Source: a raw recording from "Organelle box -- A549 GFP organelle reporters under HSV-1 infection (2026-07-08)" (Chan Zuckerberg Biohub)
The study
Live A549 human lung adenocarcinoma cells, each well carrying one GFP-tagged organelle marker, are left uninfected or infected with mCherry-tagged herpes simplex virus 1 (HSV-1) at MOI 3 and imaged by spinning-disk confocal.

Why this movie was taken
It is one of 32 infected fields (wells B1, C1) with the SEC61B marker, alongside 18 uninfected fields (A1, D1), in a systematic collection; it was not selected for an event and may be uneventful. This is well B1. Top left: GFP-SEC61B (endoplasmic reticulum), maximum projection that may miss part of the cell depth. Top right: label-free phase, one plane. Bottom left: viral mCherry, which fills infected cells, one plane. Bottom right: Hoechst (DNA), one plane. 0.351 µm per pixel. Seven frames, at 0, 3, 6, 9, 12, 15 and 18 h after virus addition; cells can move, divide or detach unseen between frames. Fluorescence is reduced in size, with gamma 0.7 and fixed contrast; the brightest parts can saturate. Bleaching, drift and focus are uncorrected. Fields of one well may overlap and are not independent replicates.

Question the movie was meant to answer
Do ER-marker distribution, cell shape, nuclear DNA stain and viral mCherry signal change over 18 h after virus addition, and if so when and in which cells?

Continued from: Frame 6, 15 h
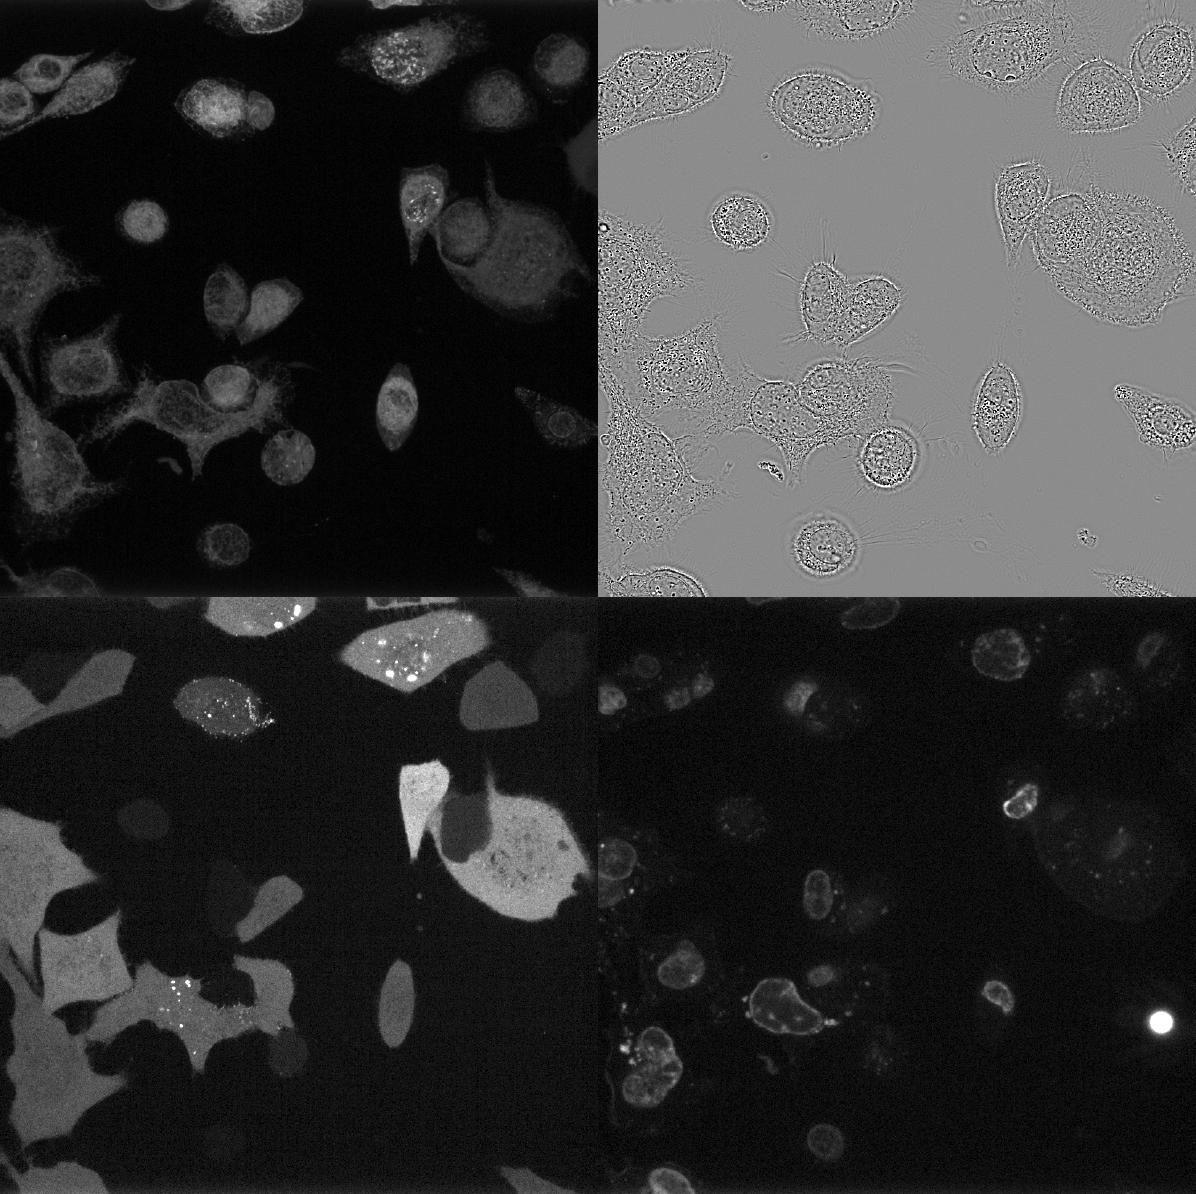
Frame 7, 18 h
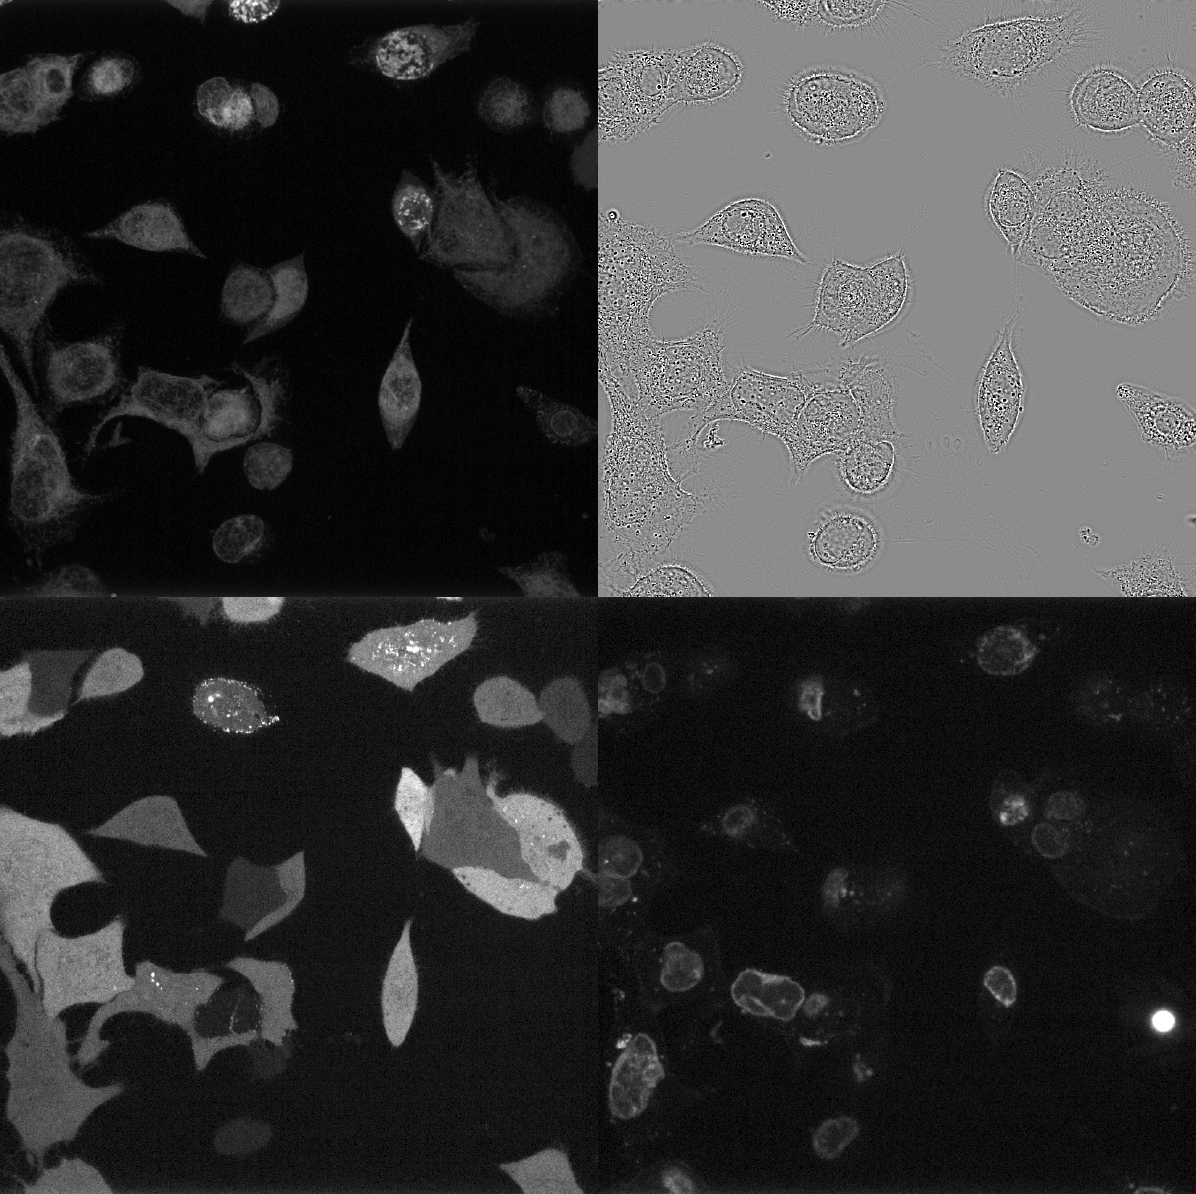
Viral expression keeps rising while some rounded infected cells re-spread, so rounding here is reversible in individual cells but not in the field as a whole. An isolated, faintly positive round cell is now a brighter triangle with two processes, and the oval cell has become a pointed spindle. The dim cell beside the giant cell has flattened into a polygon with paired nuclei. Its mCherry border with the giant cell stays sharp, so they have not fused. Renewed adhesion and protrusion are probable. Against this, several cells stay round, a polygonal cell above the giant cell has now rounded too, and the area covered by ER-labelled cells has not recovered, staying near a quarter of the field. One round cell pressed into a flat cell remains nearly mCherry-dark.

ER remodelling advances: SEC61B patches over the punctate flat cell's nucleus have coarsened into a clumped network, and a positive cell at the field edge now has them. The giant cell is bright in mCherry but lacks them, so reporter level alone does not predict this response.

The flat cell's large mCherry puncta have given way to many smaller ones, so the merging I suggested at 15 h was not one-way; fragmentation, new assembly or focus could contribute.

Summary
HSV-1 delivers its genome to the nucleus, expresses genes in a cascade, replicates in compartments that displace chromatin, and makes its glycoproteins at the ER, which SEC61B outlines. At 0 h these A549 cells were mostly spread, with reticular ER and textured chromatin. At 3 h one spindle cell had rounded and two were blebbing; by 6 h contraction was widespread, leaving retraction fibres, probably through actomyosin tension and weakening adhesion, while viral mCherry was absent except for a faint haze in the giant cell. At 9 h expression was clear there and weak in several others. It then rose cell by cell, the teardrop overtaking the giant cell by 12 h, and was detectable in nearly all by 15–18 h. DNA-rich nuclear rims with darker interiors, consistent with replication compartments, became clearly more common than in uninfected cells at 15–18 h. SEC61B mostly followed cell shape, until bright patches appeared over certain nuclei at 15 h and coarsened in one cell by 18 h. Some rounded infected cells re-spread, but others stayed round and the field did not regain its spread area. Neighbouring cells kept sharp mCherry borders, so no fusion was evident.

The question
Largely answered. Viral mCherry clearly changes: it is absent at 0 and 3 h, barely detectable in one cell at 6 h, definite at 9 h, and widespread but uneven at 15 and 18 h. Cell shape changes earlier: ER-labelled cells cover about half the field at 0–3 h, a third at 6 h and a quarter from 12 h onward. Two other infected fields also contract from 6 h, whereas three uninfected fields gain covered area throughout, so the contraction goes with infection, although it does not track mCherry in individual cells. Nuclei brighter at the rim than inside reach nearly half of those measured at 15–18 h, against about a quarter or fewer in uninfected fields; the thin rims at 9 h are not distinctive. Overall Hoechst dimming also occurs in uninfected fields and is uninterpretable. SEC61B reorganises beyond cell shape in a few positive cells, at 15–18 h, and similarly in the other infected fields but not in the uninfected ones examined. The 3 h gaps leave some cell identities uncertain.

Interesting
1. SEC61B patches form over nuclei of the teardrop, flat and edge cells, but not the giant cell, which at 15 h has more diffuse mCherry than the flat cell. They could be folded or proliferating nuclear membrane, perhaps linked to capsid export. The patches are clear and go with infection; their nature is uncertain. Test with z-stacks, lamin and capsid labels, and electron microscopy.

2. The giant cell expresses first. Its large surface may capture more virions, or its extra nucleus may favour expression. A large multinucleate cell is also first in another infected field, but ordinary-sized cells lead in a third, and in HeLa cells size did not correlate with HSV-1 gene expression (PMC10374626), so confidence is low. Test by relating 0 h area and DNA content to onset across all infected fields.

3. Cells contract before detectable mCherry, then some re-spread while expression rises. Because uninfected fields do not contract, handling alone is unlikely; incoming virus, undetected early expression or a signal from infected neighbours could each cause it. Re-spreading of some cells is fairly secure; its cause is not. Test with UV-inactivated virus, faster imaging and an immediate-early reporter.

